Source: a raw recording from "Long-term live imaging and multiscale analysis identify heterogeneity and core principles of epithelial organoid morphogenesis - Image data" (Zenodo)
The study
The authors grow patient-derived human cholangiocarcinoma (bile duct cancer) organoids and adult mouse pancreas organoids from cell clusters seeded in matrix gel in FEP-foil cuvettes. They image many in parallel, by light-sheet microscopy for up to 7 days and by bright field, to describe behaviour at the level of single cells, individual organoids and whole cultures.

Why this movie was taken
It is one of a collection of regions and time windows cropped by the authors from longer recordings to document organoid behaviour; no treatments were compared. It shows untreated human cholangiocarcinoma organoids. Green is LifeAct-mCherry (F-actin), magenta is H2B-eGFP (nuclei, chromatin); overlap looks white. Single panel, Zeiss Lightsheet Z.1, 20x/1.0; 48 frames, 30 min apart (interval from the paper), 0 to 23.5 h from the first frame. Time after seeding is unknown; medium was exchanged about every 48 h, at unknown times. Scale about 0.51 µm per displayed pixel (field about 250 µm). It is a maximum-intensity z-projection, so near and far walls and neighbouring objects overlap and depth is lost. Fixed contrast, no drift correction.

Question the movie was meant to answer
How do the size, shape, position and cell arrangement of organoids and their neighbours change, if at all, over about a day?

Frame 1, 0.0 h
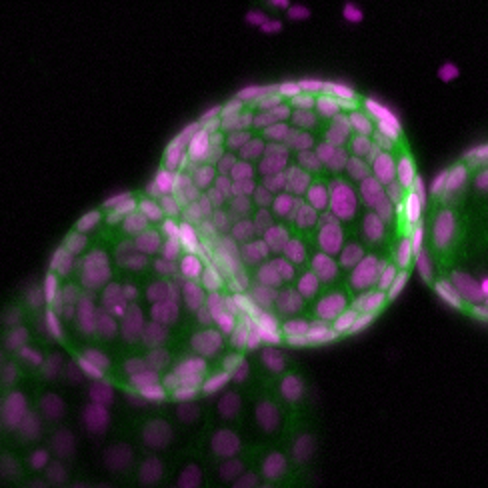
These bile duct cancer organoids are hollow epithelial cysts. Each is a single layer of cells around a fluid-filled lumen, embedded in matrix gel. In cysts like these, apical F-actin generally faces the lumen and the basal side faces the matrix. Ion and water secretion inflates the lumen, while junctions and cortical actomyosin hold the wall under tension; division adds cells to the wall. LifeAct reports F-actin at cell cortices, and H2B reports nuclei, so division, death and rearrangement can be read from chromatin. The recording asks whether untreated organoids grow, deform, move or interact over a day.

Right now the cysts are inflated and crowded. The central one, about 130 µm across, has a thin, taut wall: nuclei at its rim are flattened along the surface, and those seen face-on are rounder and vary in size, perhaps reflecting tumour aneuploidy. It presses against a smaller cyst along a flattened, actin-rich boundary, but the projection cannot show whether two walls persist there or the lumens connect. A third cyst abuts its opposite side, near one unusually F-actin-rich cell that may be contracting or simply expressing more reporter. A larger, dimmer cyst underlies the pair, probably at another depth. Compact, bright chromatin in the third cyst could be a dying or mitotic cell.

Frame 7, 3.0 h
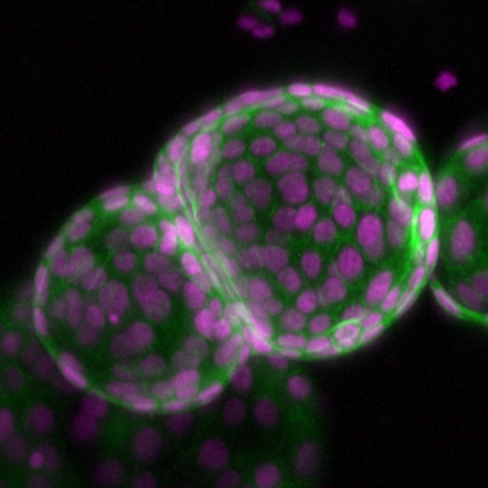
The cysts keep inflating while their walls renew. The central cyst widens by about 4% and the smaller one by about 8%, and their outer edges move apart while the boundary between them stays put, so lumen filling probably outpaces leakage while the wall spreads to cover the larger surface. Division feeds that wall: at 1.0 h one central-cyst cell has rounded inside an F-actin cortex with its chromatin in a metaphase plate, and by 1.5 h two small daughter nuclei lie side by side in the layer. A second cell near the lower rim has gained a rounded F-actin outline at 3.0 h and may be entering mitosis.

Face-on nuclei also travel together, about 15–20 µm toward the third cyst and lower rim, farther than expansion alone explains, suggesting collective migration or rotation of the wall. The F-actin-rich patch holds until 2.5 h, then thins, favouring changing actin organisation or cell orientation over reporter level alone. The flattened boundary persists with parallel actin lines, compatible with two apposed walls.

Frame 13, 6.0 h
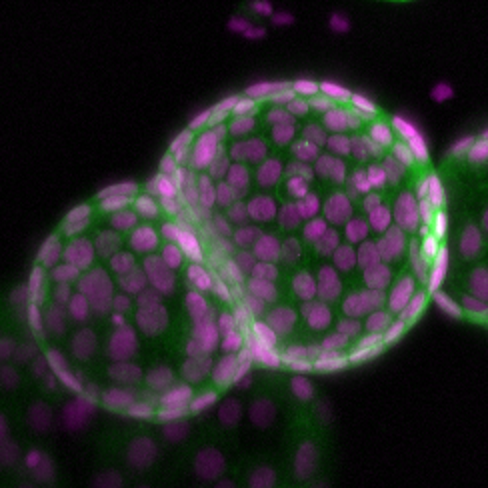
The cysts are now adding cells through many overlapping divisions. In the central cyst, a cell with a large nucleus rounds up and holds a metaphase plate at 4.0 h, and by 4.5 h two smaller daughters sit on either side of where the plate lay. A third-cyst cell goes from condensed chromatin at 3.5 h to separated plates at 4.0 h. The lower-rim cell flagged earlier condenses its chromatin, then loses its rounded outline, though its daughters are not resolved. Two other rim cells nearer the septum round up side by side at 4.5–5.0 h and have flattened back into the wall by 6.0 h, when two more central-cyst cells have condensed chromatin.

Daughters settle side by side in the wall, so division probably supplies cells while fluid secretion drives expansion. Both main cysts grow a further 5–6% in diameter, so filling has not slowed, whereas the collective nuclear drift slows after about 4.5 h.

The F-actin-rich patch beside the third cyst brightens again along with strong H2B signal, so high reporter expression or overlapping cells regains weight over the actin reorganisation I favoured. The boundary stays flat, with no visible opening.

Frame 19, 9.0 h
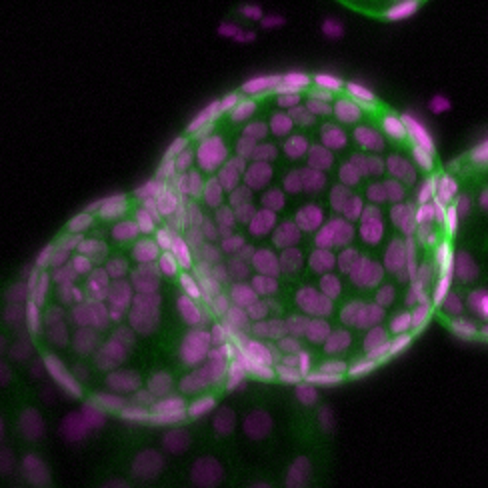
Fluid has apparently passed abruptly from the smaller cyst into the central one. Until 8.5 h both inflate slowly, by about 3% in diameter since 6.0 h, with the septum still. Within the next half-hour the septum jumps 10–14 µm toward the smaller cyst, whose diameter falls by about 4% and whose face-on nuclei crowd together, while the central cyst gains about 3%. Treated as joined spheres, the pair keeps its total volume, arguing against leakage into the gel. Indentation of a sealed cyst should push its far wall outward, but that wall moves inward. A small septal opening draining the smaller lumen fits best, though none is visible. In MDCK cysts, too, one lumen grows as its neighbour shrinks before they fuse (PMC12238380).

Proliferation continues. The two condensed central-cyst cells reach anaphase by 6.5 h, and two more near the third cyst have daughters by 7.0 and 8.0 h. A smaller-cyst plate at 8.5 h is gone by 9.0 h. The lower-rim plate at 8.5 and 9.0 h stands perpendicular to the wall, so its spindle probably lies in the plane of the epithelium, keeping both daughters in the layer.

From 8.0 h, the third-cyst contact broadens into a lens-shaped zone crossed by a sharp F-actin line, suggesting that the bright patch is partly overlapping walls.

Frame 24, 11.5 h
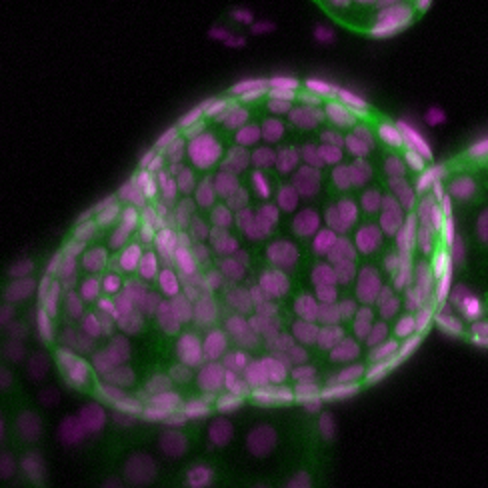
The central and smaller cysts are apparently fusing. Up to 9.5 h their boundary spans the whole contact; from 10.0 h its lower part frays, and by 10.5–11.5 h only the upper part remains as an F-actin line. The lower cleft flattens into an almost continuous outer wall with nuclei on both sides, which overlap or tilting in the projection would not easily explain. The cells have probably remodelled their junctions, opening the septum at one edge and joining the lumens, though the opening itself is not resolved.

The smaller cyst's far wall keeps drawing inward, by nearly 10 µm, and folds locally by 11.5 h, while its face-on nuclei stay crowded. A wall losing lumen fluid faster than its cells can contract or rearrange would buckle in this way.

Division continues: a plate beside the septum at 10.0 h becomes two chromatin masses by 10.5 h, and a smaller-cyst plate at 11.0 h is gone by 11.5 h. The lower-rim plate lasts until 10.5 h, a prolonged metaphase of about 2 h. Two small bright chromatin bodies appear where the septum has opened at 10.5 h, and at least one stays compact, so a local cell death there is possible. The third-cyst contact remains closed.

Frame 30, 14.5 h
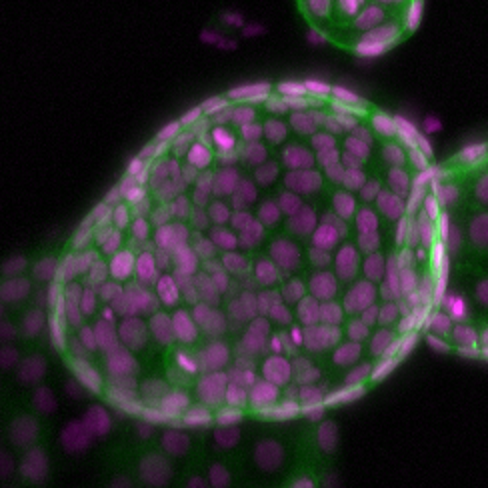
The two cysts have merged into one. The remaining septum recedes from the lower edge, where it first frayed, toward the upper cleft: a weakening F-actin line still hangs from that cleft at 12.0–13.0 h, has nearly faded by 13.5 h, and no partition spans the junction by 14.5 h. Septum cells were probably drawn into the outer wall by junction remodelling and actomyosin contraction; I see no wave of fragmented nuclei that would suggest loss by death. With pressure shared, wall tension rounds the pair: both clefts flatten, the far-wall fold disappears by about 13.0 h, and the long axis shortens by a few percent.

Division continues through this reshaping. The unusually large nucleus near the upper cleft condenses at 13.5 h, forms a long metaphase plate inside a large actin cortex at 14.0 h, and yields two chromatin masses by 14.5 h, so it remains division-competent. Another plate separates between 14.0 and 14.5 h.

The third-cyst contact stays closed. That cyst's compact chromatin persists without dividing, favouring a dying cell.

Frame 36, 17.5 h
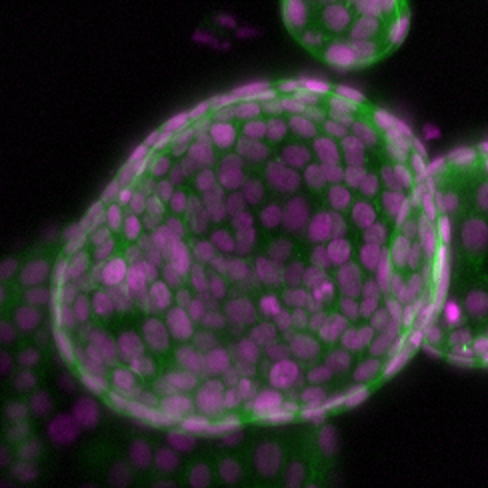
The merged cyst has settled into a stable, egg-shaped epithelium with one wall. Its length barely changes, its width increases slightly and the former upper cleft is now almost straight, so the fast rounding driven by wall tension is largely over. No septum returns, which supports true fusion.

Proliferation continues. The lower plate at 14.5 h is gone by 15.0 h. In the central wall, a plate seen at 15.5 h separates by 16.0 h into two masses on either side; a neighbouring rounded cell loses its plate over the same step, its daughters unresolved. At least one new cell has condensed chromatin at 17.5 h.

The third cyst's overlap widens by about 6 µm while the merged cyst's edge holds still. Both rims remain distinct, so it is probably expanding or sliding over its neighbour, not fusing. The cyst above sinks 5–6 µm toward the merged wall and shifts about 9 µm sideways. Free chromatin fragments near it drift sideways the same way by about 4 µm while the merged cyst stays put, so local gel movement probably carries part of this shift, with growth or migration supplying the rest. The third cyst's compact chromatin persists, still favouring death over mitosis.

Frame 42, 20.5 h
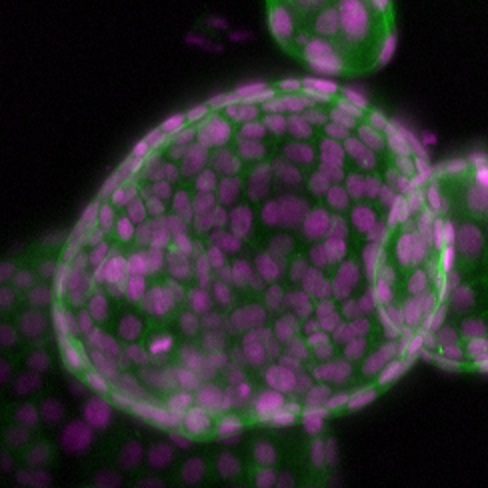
The merged cyst is now adding cells without enlarging: its outline barely changes, yet division runs through much of its wall. One cell has condensed chromatin at 19.0 h, a plate at 19.5 h and two parallel chromatin masses at 20.0 h. Another condenses at 20.0 h and reaches metaphase by 20.5 h. A plate in the underlying cyst at 20.0 h shows that division is not confined to the fused wall. New cells probably pack more densely until secretion restarts expansion.

The third cyst's leading edge advances about 8 µm further across its neighbour, mostly after 19.5 h, while its visible upper edge lowers. That combination favours sliding or deformation over uniform swelling; both walls remain distinct, with no fusion. Its long-persistent compact chromatin vanishes between 19.0 and 19.5 h without visible daughters, fitting clearance or displacement of a dead cell.

The cyst above moves sideways by about 8 µm and nearly reaches the merged wall. Free chromatin fragments beside it drift about 5 µm the same way, so moving gel probably carries much of this shift, while the merged cyst stays put.

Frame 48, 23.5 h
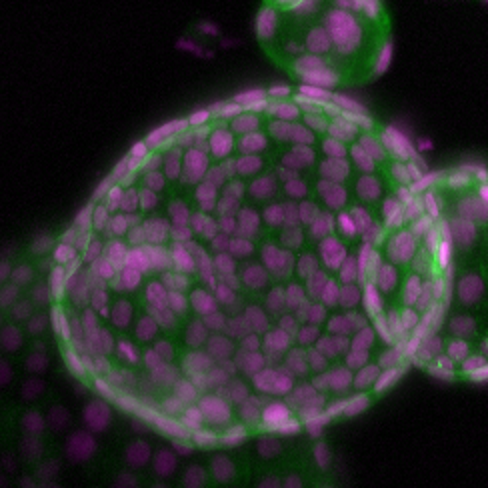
The merged cyst ends the day as a stable, dividing epithelium, with its size and single-lumen shape nearly unchanged. Two of its cells hold metaphase plates at 21.5 h, the larger in the former smaller cyst's territory inside a rounded F-actin cortex, and both plates are gone by 22.0 h. Another plate lasts from 22.0 to 22.5 h, and two more cells have condensed chromatin at 23.5 h. A small compact chromatin body in the lower wall, traceable back to where the septum opened, disappears after 22.0 h without visible daughters, so occasional death probably offsets some of the division.

From 22.0 h, a curved F-actin line separates from the rim on the flank farthest from the third cyst, probably a shallow fold or a wall edge at another depth.

The third cyst's leading edge advances about 6 µm further, with both rims distinct and no fusion. The cyst above now appears to touch the merged wall, its own wall still separate. Isolated chromatin fragments shift about 4–6 µm in the same general direction, so gel movement still contributes. Contact alone therefore does not ensure fusion.

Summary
Bile duct cancer cysts behave as pressurised epithelia: lumen fluid, probably secreted, stretches one cell layer, cortical actomyosin resists, and division adds cells. Until 8.5 h both main cysts inflated steadily, by about 13% (central) and 16% (smaller) in diameter, while nuclei drifted together within the central wall, most clearly before 4.5 h. Division continued throughout, shown by chromatin plates separating into daughter masses.

Between 8.5 and 9.0 h the septum jumped 10–14 µm toward the smaller cyst, which shrank as the central one grew. This fits fluid draining through an early opening. From 10.0 h the shared septum frayed at its lower edge, and it receded until no partition spanned the pair at 14.5 h. Wall tension probably then flattened the clefts and produced an egg-shaped cyst, largely stable after 17.5 h. How the septal cells left is inferred: I saw no wave of death, so junction remodelling into the outer wall is likeliest.

The third cyst overlapped its neighbour increasingly without fusing, and another cyst approached the merged wall. Occasional compact chromatin disappeared without daughters, consistent with cell death.

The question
Organoid size, shape, position and arrangement all changed, and the movie answers this partly to clearly. Growth of the separate cysts came mainly before 9 h. The clearest event is two cysts becoming one: two rounded bodies at 0.0 and 6.0 h, a partial septum at 11.5 h, and one outline at 17.5 and 23.5 h. Neighbours moved too: the third cyst's projected overlap nearly doubled, from about 22–26 µm at 11.5 h to about 44 µm at 23.5 h, and the upper cyst came to the merged wall. Free chromatin fragments near the upper cyst drifted about 37 µm over the day while the merged cyst stayed in place, so gel movement contributes to these displacements. Projection hides the lumen opening, true contacts and volumes. One field cannot show how common fusion is.

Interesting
1. The smaller cyst stopped growing and shrank in one half-hour step, an hour before the septum visibly frayed. The central cyst gained about what it lost if both are treated as spheres, so a small opening may have joined the lumens first. Confidence is moderate: leakage or indentation alone fits less well, but volumes come from projections. In MDCK cysts, too, one lumen grows and its neighbour shrinks before their separating junctions break (PMC12238380). Lumen dye injected into one cyst, with faster three-dimensional imaging, would time the connection.

2. A band of crowded nuclei with diffuse F-actin persists in the former smaller cyst's territory at 17.5 and 23.5 h. It may be a septal remnant remaining as a ridge, so fusion could be less complete than the outline suggests. Confidence is low because the underlying cyst overlaps there. The original z-stack and photoconverted septal cells would test this.

3. A very large nucleus formed a long metaphase plate at 14.0 h and separated by 14.5 h, while another cell's plate lasted about 2 h. Polyploid or aneuploid tumour cells may keep dividing, some with delayed chromosome alignment. Division is fairly certain, ploidy is not. DNA quantification, centromere labelling and tracking with checkpoint inhibition would help.

